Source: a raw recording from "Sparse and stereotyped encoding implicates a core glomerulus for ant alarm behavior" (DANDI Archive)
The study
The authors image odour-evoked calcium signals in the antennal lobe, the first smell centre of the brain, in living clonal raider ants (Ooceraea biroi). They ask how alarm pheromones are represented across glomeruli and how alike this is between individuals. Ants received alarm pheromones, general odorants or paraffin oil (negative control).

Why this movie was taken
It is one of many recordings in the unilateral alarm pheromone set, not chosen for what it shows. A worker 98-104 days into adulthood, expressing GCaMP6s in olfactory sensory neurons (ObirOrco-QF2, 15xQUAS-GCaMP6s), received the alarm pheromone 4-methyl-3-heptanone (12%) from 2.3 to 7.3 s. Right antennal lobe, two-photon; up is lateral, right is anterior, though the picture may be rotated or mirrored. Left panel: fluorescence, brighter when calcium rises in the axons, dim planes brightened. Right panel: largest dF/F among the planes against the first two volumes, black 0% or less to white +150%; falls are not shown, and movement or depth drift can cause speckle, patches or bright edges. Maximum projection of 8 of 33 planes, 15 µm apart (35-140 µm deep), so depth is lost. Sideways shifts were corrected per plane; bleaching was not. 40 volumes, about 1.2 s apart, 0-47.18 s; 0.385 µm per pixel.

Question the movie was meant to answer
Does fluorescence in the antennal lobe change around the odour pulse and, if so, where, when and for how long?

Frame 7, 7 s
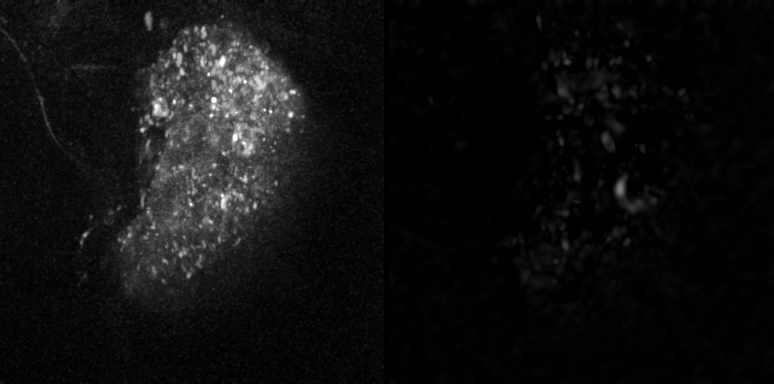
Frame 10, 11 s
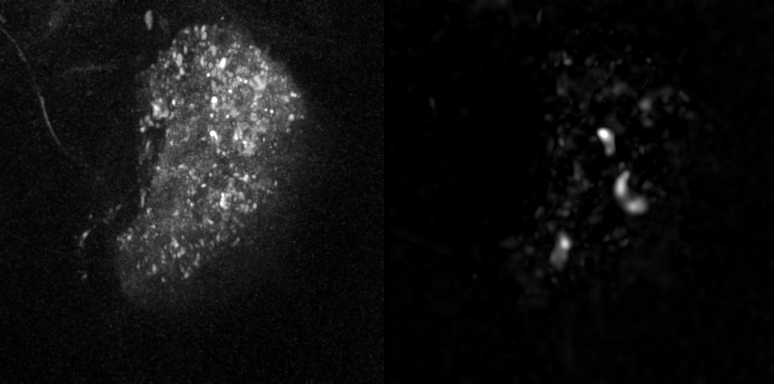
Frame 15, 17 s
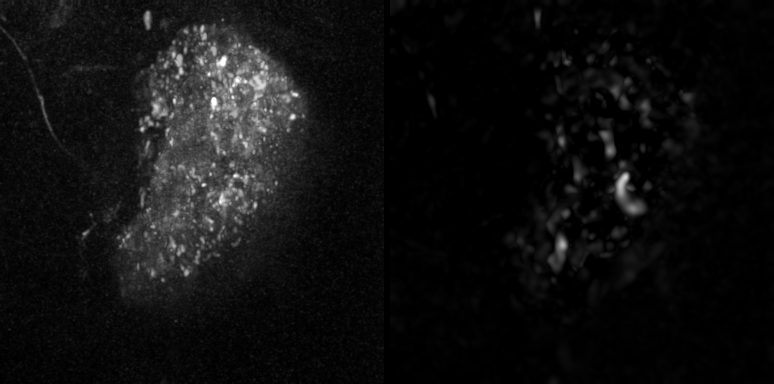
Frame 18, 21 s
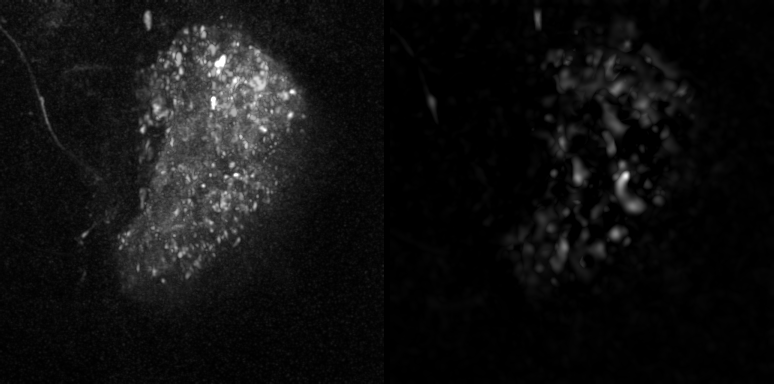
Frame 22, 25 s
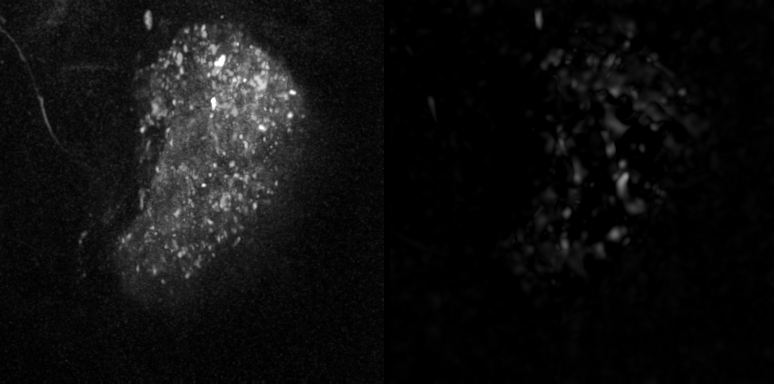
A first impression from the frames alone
Each site has its own onset, peak and decay after one pulse, and the earliest to start is the slowest to clear. In the frames, the crescent is hinted at by 5 s and distinct at 6 s, the posterolateral site rises steeply from 7 s, and the medial site emerges at 8 s. All keep building to 10-11 s although the valve closed at 7.3 s. The posterolateral site is below half its peak by 17 s, the medial site by about 23 s and the crescent by 25 s. A single odour-clearance curve or one GCaMP6s decay constant applied to all sites would not give this divergence. Inference: receptor classes may differ in sensitivity to residual pheromone or in adaptation, or terminals may differ in calcium clearance or presynaptic inhibition. Time course could then carry information beyond which glomeruli are active. Drift may have lengthened the crescent's signal.

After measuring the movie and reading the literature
One alarm-scent puff fades at different speeds
In one recording of one ant, three spots in the smell centre lit up within about two seconds of each other after a puff of alarm scent, but one faded about twice as fast as the others; the full pattern did not repeat in the same ant and its cause is untested.

The complete pattern appears in one of four recordings of this odour and dose, so it describes one recording of one ant. The deciding tests - odour measured at the antenna, a concentration series, per-plane traces corrected for depth drift - cannot be run here.

What is seen is solid. After one 5 s pulse of 4-methyl-3-heptanone, three sites reached half their peak at 7.3 s (crescent), 8.3 s (posterolateral) and 9.05 s (medial), and fell to half at 27.1, 15.0 and 20.3 s. Bootstrap ranges for half-decay do not overlap, and decay order survives four ROI thresholds. But decay constants separate only the posterolateral site (5.6 s) from the others (11.9 and 13.2 s, overlapping). Parts of one site differ as much as crescent and medial do. Onset gaps are about one volume. Earliest-is-slowest fits the crescent only.

The maximum projection could contribute: it discards depth, mixes planes taken at different moments and lets drift swap structures. Sideways shift, bleaching and clipping do not explain the result; axial drift is not excluded.

The cause is untested. The first reader argued that one clearance curve could not produce this. A linear one could not, but one slowly clearing pulse read through different, steep sensitivities predicts held-out frames best (rms 5.6-5.9, against 6.7 for site-specific decay and 11.8 for one linear shape). With a shallow curve it does worse than site-specific decay (7.6), and the medial site, starting after the posterolateral one yet outlasting it, remains awkward. Rise after valve closure is ordinary for this set-up, whose authors take frames 1-5 as baseline and 9-14 as peak.

Repeats count against a fixed code. In the same ant's second trial the posterolateral site is silent, crescent and medial start together, and the crescent outlasts the medial only weakly (P 0.91). In both other ants a different, top site starts first and nominally lasts longest, but the decay order is uncertain in one (P 0.58) and both recordings move.

The source paper could not be read. The follow-up's captions describe per-glomerulus time series including source data; the passages read make no timing comparison between glomeruli. The nearest opened work is Camponotus, where projection-neuron responses already differ in peak time and decay across glomeruli; fly receptor axons show on, off and prolonged forms. What is left as new is one example in sensory axons of this ant with its alarm pheromone: a new case of a known kind, of low interest.

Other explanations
1) Site-specific adaptation, calcium clearance or presynaptic inhibition: about 25%. For: linear site-specific time constants (PL 2.9, crescent 13.1, medial 8.7 s) fit adequately and beat the shallow sensitivity model held out; at PL = 40% medial is 23% on the rise and 57% on the fall. Against: loses to steep sensitivity held out; full order not repeated.
2) Axial drift, or structures at different depths mixed by the maximum projection: about 25% as main cause of the decay differences. For: the two ends of PL decay at 15.7 and 24.2 s; PL is silent in the same-ant repeat; correlation falls with time. Against: PL rises with the others; no step in its surround and no lateral shift at 12-16 s.
3) Plane-scan skew and 1.2 s sampling: likely contributes to onset order; cannot explain decay differences.
4) Bleaching, clipping or noise alone: under 5%; bleaching is smooth, clipping works the other way, responses exceed null ROIs.

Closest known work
Nearest, opened: PMC2841603 (passages), ant Camponotus fellah. Same: time to peak varies across glomeruli and odours, some peaking after stimulus end, with phasic, phasic-tonic and prolonged returns over seconds. Differs: projection neurons, 1 s aliphatic odours (including 2-heptanone). Left as new: the same kind of diversity in sensory axons of a clonal raider ant to its alarm pheromone, from one recording.
PMC5960692 (opened, passages): Drosophila ORN axons. Same: on, off and prolonged calcium time courses across glomeruli. Differs: fly, general odours; post-odour patterns at this layer did not let past odour identity be predicted, which weakens a timing-code reading.
PMC11265976 (opened): same species, indicator, set-up and odour; per-glomerulus time series plotted; no between-glomerulus timing comparison seen.
PMC3499765 (opened, passages): Drosophila OSN dynamics depend on receptor type; not calcium in axons.
PMC11449909, PMC5524537, PMC4994068, PMC3226658 (not opened; abstracts): ORN adaptation, gain control, presynaptic GABA, calcium stores.

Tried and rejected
Rejected: noise (null ROIs); clipping as cause; lateral motion; dependence of decay order on ROI threshold in this movie; one linear shape for all sites (held-out rms 11.8); 'no single clearance curve can do it'; a strict earlier-means-slower rule (PL breaks it); stereotyped order across trials or ants. Corrected from my first version: PL exceeds the null only to about 15.7 s without gaps, and the sensitivity account holds up only with a steep curve. Other movies are motion-affected (image correlation down to 0.45 in rec_16001835, 0.53 in rec_15994014, 0.64 in rec_15991902).

